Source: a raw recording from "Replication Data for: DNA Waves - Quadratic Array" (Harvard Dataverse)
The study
Cell-free polymer physics. The authors push solutions of purified, stained DNA through a square array of fixed micropillars and film the fluorescence. DNA length (1 to about 166 kbp), concentration, buffer and pressure vary between recordings, to compare the DNA's behaviour across conditions. Nothing is alive or enzymatically active.

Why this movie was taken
It is the 25 mbar recording among several with the same solution at nominal pressures up to 750 mbar: phage lambda DNA (48.5 kbp), 400 ng/µL in 5x TE with beta-mercaptoethanol (probably 3%). Single-channel widefield fluorescence, 10x, probably mid-array. Grey is DNA-bound dye (YOYO-1 according to the paper); brightness roughly follows local DNA amount and illumination. Pillars (pitch about 18 µm) and walls are dark. About 1.60 µm per pixel (inferred). 225 frames, 42.1 ms apart, 1.31 to 10.74 s into a 120 s recording; each averages two raw frames (19 ms exposure). Contrast is fixed within this movie (gamma 0.8), not comparable with others. When pressure was switched on or off and the flow direction are not recorded. Fluid can pass several pillars between frames; single molecules are not resolved. The excerpt was not chosen for its content and may be uneventful.

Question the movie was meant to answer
At this pressure, how is DNA fluorescence distributed among the pillars, and does the distribution change over time?

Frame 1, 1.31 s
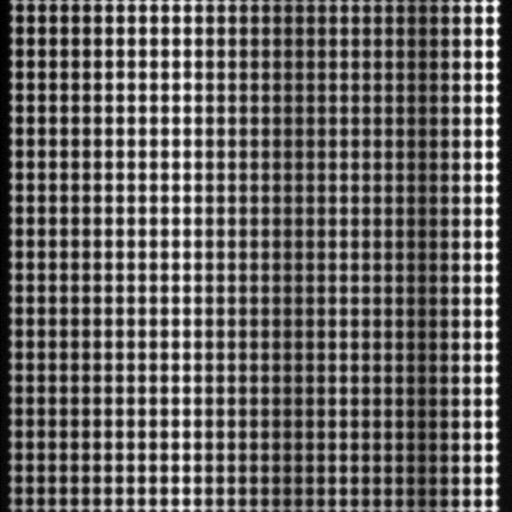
The system is a crowded solution of lambda DNA threaded through a lattice of fixed pillars. Each molecule is a flexible coil about a micrometre across at rest, but its roughly 16 µm contour length nearly matches the pillar pitch. At 400 ng/µL the coils overlap, at about four times the overlap concentration in related work (PMC10893274), so neighbours hinder one another's motion. Flow squeezed between pillars can stretch the chains, while thermal motion recoils them. In other work, when stretching outpaces relaxation, elastic stresses can destabilise flow even without inertia, and DNA can gather into travelling waves. This recording tests whether 25 mbar, the low end of the series, produces such redistribution.

At present the DNA fills the spaces between pillars throughout the array, with no patches or oblique wavefronts. Its signal varies across the channel in long lanes parallel to the side walls: strong beside one wall, only about half as strong a few pillar columns inward, and almost as strong as at the wall again about a third of the way from the opposite wall. Related work reads such stripes at low flow as uneven sample concentration plus focusing of DNA in the inlet channels (PMC10893274). Other recordings of this same array place their lanes elsewhere, so lamp unevenness or channel depth can hardly be the main cause. One frame cannot show whether the solution is moving.

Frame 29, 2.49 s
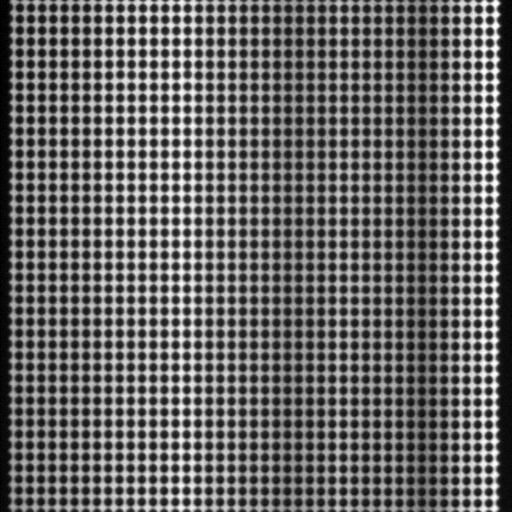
The DNA solution is flowing steadily along the lanes, although the lanes themselves barely change. Faint unevenness in the DNA, about 0.5% of the local signal and only a pillar pitch or two long, travels along the columns at roughly 90 µm/s, toward the end of the view that holds two irregular pillars. Chains therefore pass about five pillars each second, and fresh DNA continually replaces what was in each gap, so the fixed lanes are streams rather than standing material.

The strong lane beside one wall, the weak lane a few columns inward and the raised lane nearer the opposite wall keep their places, and no patch or wave of concentrated DNA crosses the array. There is a very slight exchange between streams: the raised lane gains about 0.4% and the inner flank of the strong lane loses about 0.5%, changes too small to see by eye but about ten times the scatter between frames. Diffusion cannot blur the lanes in this time, since even dilute lambda DNA, at roughly 0.5 µm²/s, spreads only about a micrometre. Steady laminar flow with little sideways exchange fits best.

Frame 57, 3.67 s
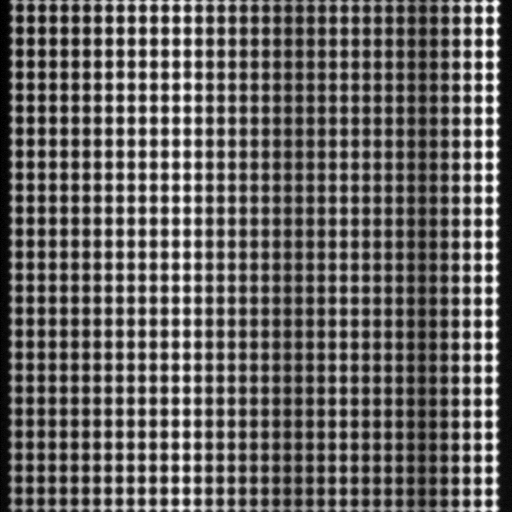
The DNA keeps streaming along the columns at about 90 µm/s with no travelling patch or front, so any large-scale elastic instability remains undetected about 2.4 s into the excerpt. The lanes stay in register with the same pillar columns, while the raised lane is now about 0.8% stronger than at the start and the strong lane's inner flank about 1.2% weaker.

The lanes' shape fits neighbouring streams that carry unequal DNA or bound dye. The raised lane is a broad hump with a peak one or two pillar gaps wide, and the weak lane is only a few gaps wide, finer than lamp unevenness usually is. Around individual pillars the DNA shows no consistent difference between upstream and downstream sides. However, the sheltered gaps between successive pillars along the flow carry about 19% less signal than the gaps between side-by-side pillars, through which the stream passes. In related work, dark zones of low DNA form in these sheltered gaps at higher flow speeds (PMC10893274), and in this same array the deficit grows to about 28% at 300 and 750 mbar. Mild depletion there is possible at 25 mbar, but pillar shape could account for much of it.

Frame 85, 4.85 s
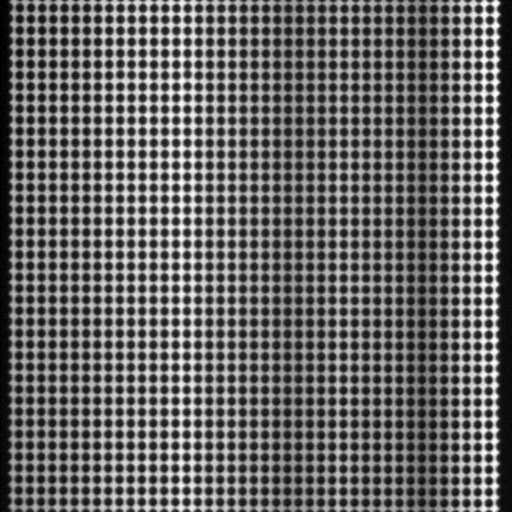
The DNA continues to flow along its lanes at an unchanged speed of about 90 µm/s, with no wave or patch between 3.67 and 4.85 s. The narrow raised lane stays centred on the same pillar gap, and its slow gain reaches about 1.1%, while the inner flank of the strong lane has lost about 1.8%.

The speed now matters on the chains' own timescale. At about 90 µm/s a chain passes one 18 µm pitch in roughly 0.2 s, whereas a relaxation time of 1.43 s was used for 400 ng/µL lambda DNA in related work (PMC10603618). The chains thus meet new pillars about seven times within one relaxation time, so they probably cannot fully recoil between pillars. The flow is therefore not too gentle for elastic effects, yet the DNA does not gather into waves: repeated deformation alone is not enough here. In square arrays of similar size, low flow speeds likewise look laminar with little chain orientation, and ordered waves appear only at higher speeds (PMC10893274). The total DNA signal shows no fading, as expected when fresh DNA keeps flowing in.

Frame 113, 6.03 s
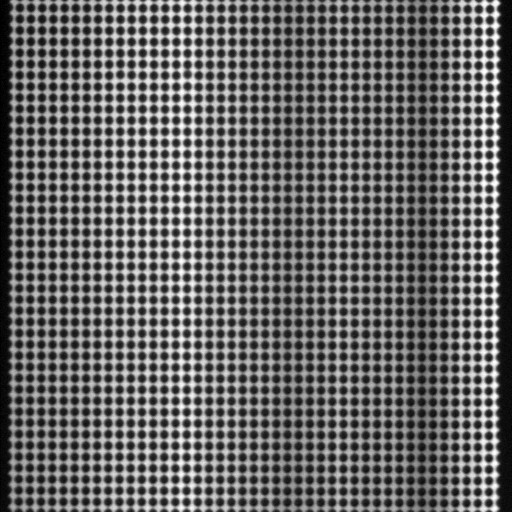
The DNA solution still streams along the array without waves through 6.03 s, and its lanes keep their positions. The slow exchange between lanes continues: the raised lane is about 1.7% stronger than at the start and the strong lane's inner flank about 2.2% weaker, with the total signal nearly constant.

With flow established, the lanes argue against strong sideways mixing. The raised lane peaks in the same gap at both ends of the view, some 45 pillar rows apart, and the weak lane's minimum also stays in one gap. In other work, DNA waves carry neighbouring streams across one another and mix them (PMC10603618), which would blur such lanes downstream. Two irregular pillars, one of them in the raised lane, change the DNA signal only in the gaps next to them; a row or two downstream it is back within about 2% of normal, so local imperfections seed no visible disturbance. Speed is not uniform: the DNA in and just inside the strong lane moves more slowly, at roughly 30–80 µm/s, although DNA beside the opposite wall keeps the usual speed. Denser, more viscous solution could explain that in part, but the movie does not measure viscosity.

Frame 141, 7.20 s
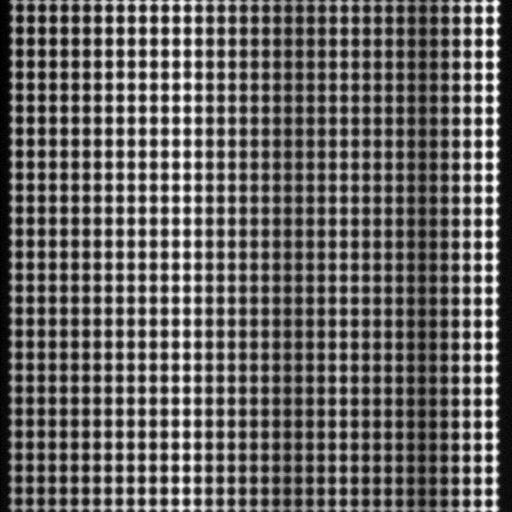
The DNA solution keeps flowing at about 90 µm/s, and its lanes continue to change slowly rather than flicker. By 7.20 s the raised lane has gained about 2.1% since the start, while the inner flank of the strong lane has lost about 2.7% and the weak lane about 1.8%. The raised lane's side toward the nearer wall has changed by less than 0.5%, so the lane is standing out a little more sharply there, not softening or spreading.

The opposite signs in different streams, with the total signal steady to about 0.2%, rule out a simple change in lamp strength or general fading. DNA or bound dye is being shared slightly differently among the streams. A slow change in what the inlet supplies to each stream, or a small sideways shift of the streams, could do this, and the movie cannot tell which. Diffusion is too slow to matter: even dilute lambda chains would spread only 2–3 µm in 6 s. No large-scale fluctuation accompanies the drift, so it looks like a gradual change in steady laminar flow rather than the start of elastic waves. Fluctuations inside single gaps, or faster than the frame interval, could still be hidden.

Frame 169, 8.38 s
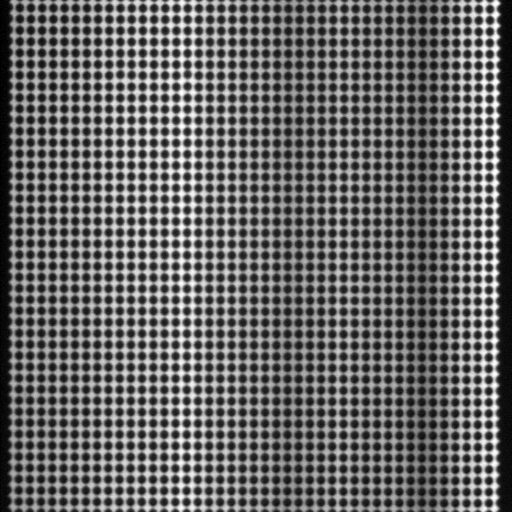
The DNA solution again flows without waves or patches. Through 8.38 s the raised lane peaks in the same pillar gap and the weak and strong lanes keep their places, while the slow exchange goes on: the raised lane is about 2.6% above its starting level and the strong lane's inner flank about 3.2% below.

Because flow keeps supplying DNA, even a slanting lane could look stationary, so the lane's straightness is the test of sideways movement. The raised lane follows one gap across about 45 pillar rows, so DNA moving along it is displaced sideways by less than about one pitch in 45, or roughly 2% of the distance travelled. At about 90 µm/s that means less than about 2 µm/s. The lattice thus guides the streams straight along its columns, as expected for laminar flow without large elastic waves. For comparison, the same solution in the same array at 750 mbar forms broad patches that change the local signal by about 10% at the scale of several pillars; at that scale the DNA here varies by about 0.2%.

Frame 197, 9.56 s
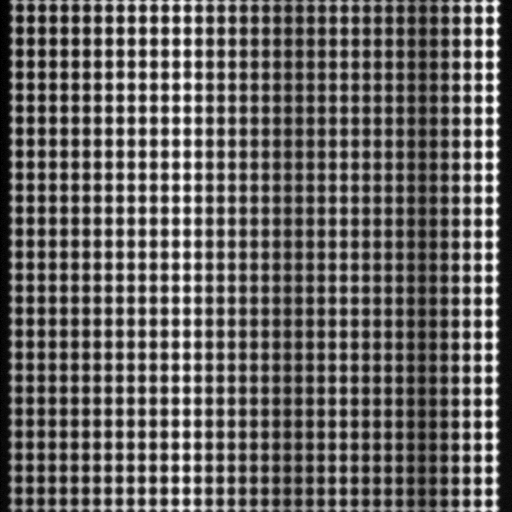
The DNA solution keeps streaming at about 90 µm/s through 9.56 s, with no wave or patch. The raised lane's gain has reached about 2.9% and the loss on the strong lane's inner flank about 3.7%. The raised lane's edge toward the nearer wall becomes slightly more distinct as the peak strengthens, so DNA is not spreading sideways there.

The steady period now exceeds 8 s, several times the 1.43 s relaxation time used for this DNA in related work (PMC10603618), and many pillars have been passed in that time. No slow accumulation has appeared: the gaps keep similar DNA signal along each lane, within about 3%, with no growing deposit on pillars and no depleted stretch beyond them. Since the solution is flowing, this argues against appreciable trapping of DNA by the lattice in this window. DNA spends about 9 s crossing the view, yet its signal does not fall steadily from the upstream to the downstream end, so bleaching during the passage is also slight. The lanes predate this excerpt. Uneven supply and focusing in the inlet channels are the explanation given for similar stripes in related work (PMC10893274), though their origin cannot be tested here.

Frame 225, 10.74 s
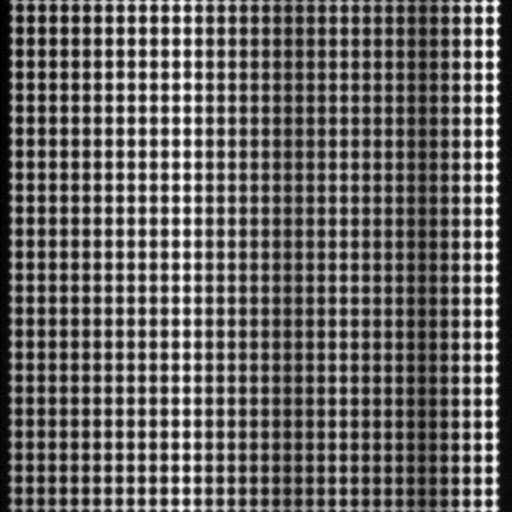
The DNA solution ends the excerpt still flowing at about 90 µm/s, with its lanes in the same places but slightly rebalanced. Since 1.31 s the raised lane has gained about 3.3%, the inner flank of the strong lane has lost about 4.2%, and the weak and strong lanes have each lost about 2.5%, all in a steady, one-way trend, while the total signal stays within 0.3%.

For this 9.4 s window, then, DNA signal is unequal across the channel, nearly uniform along it, and almost constant in time, with no large waves or patches. The chains have travelled about one full length of the view, meeting a new pillar every 0.2 s or so, faster than they are likely to relax fully, yet without visible large-scale redistribution. Steady laminar flow along the lattice is the best reading; still solution is excluded by the moving unevenness. Fixed optical or depth differences are also unlikely as the main cause of the lanes, because the same array shows different lanes in recordings at other pressures. What slowly shifts DNA between the streams, and how far the chains are stretched, remain unknown.

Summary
Overlapping, flexible lambda DNA chains flow through the gaps of a fixed pillar lattice. When flow deforms such chains faster than they recoil, their tension can, in other work, destabilise the flow and gather DNA into waves. Here, from 1.31 to 10.74 s, no wave or patch forms. At 1.31 s the signal already lies in lanes parallel to the side walls: strong beside one wall, about half as strong a few columns inward, and raised again about a third of the way from the opposite wall. These lanes keep their places at 3.67, 6.03, 8.38 and 10.74 s. Faint unevenness in the DNA travels along them throughout, at about 90 µm/s over most of the channel and more slowly in and just inside the strong lane, so the lanes are moving streams. A slow, one-way rebalancing accompanies the flow: the raised lane gains about 3.3%, the strong lane's inner flank loses about 4.2%, and the total signal stays within 0.3%. No DNA builds up on pillars. Steady laminar flow with little sideways mixing fits best. Chain stretching remains unmeasured.

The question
The movie answers the question for these 9.4 s. DNA fluorescence occupies the gaps throughout the array, unequal across the channel but nearly uniform along it. Comparing 1.31 s with 10.74 s shows the same lanes, changed by only a few per cent, too little to see by eye; 3.67, 6.03 and 8.38 s show no wave, patch or front in between. Other recordings of this array show different lanes, so the pattern comes mainly from the solution, not from lamp or channel depth, although dye content may still contribute. At 750 mbar the same solution forms broad patches, so their absence at 25 mbar is meaningful. The rest of the 120 s recording and fluctuations within gaps or between frames are not tested, and one pressure cannot reveal a threshold.

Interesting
1. The chains pass a pillar about every 0.2 s, several times faster than the 1.43 s relaxation time used in related work (PMC10603618), yet no waves form. I am confident of the flow and the missing waves, less so of how far chains stretch. Polarization imaging, or sparse labelled lambda molecules among unlabelled DNA, would show whether they are extended.

2. The DNA lanes stay straight across about 45 pillar rows while slowly exchanging a few per cent. Uneven supply and focusing in the inlet channels are likely origins (PMC10893274), but the cause of the drift is open. Filming the inlet and array together would show whether each change arrives from upstream.

3. The DNA moves more slowly in and beside the strong lane, at roughly 30–80 µm/s, and the sheltered gaps between successive pillars carry about 19% less signal than the side gaps. Denser solution and mild depletion could explain these, but pillar shape or wall effects could too; confidence is low. Tracer beads at higher magnification, with plain dye as a control, would separate them.

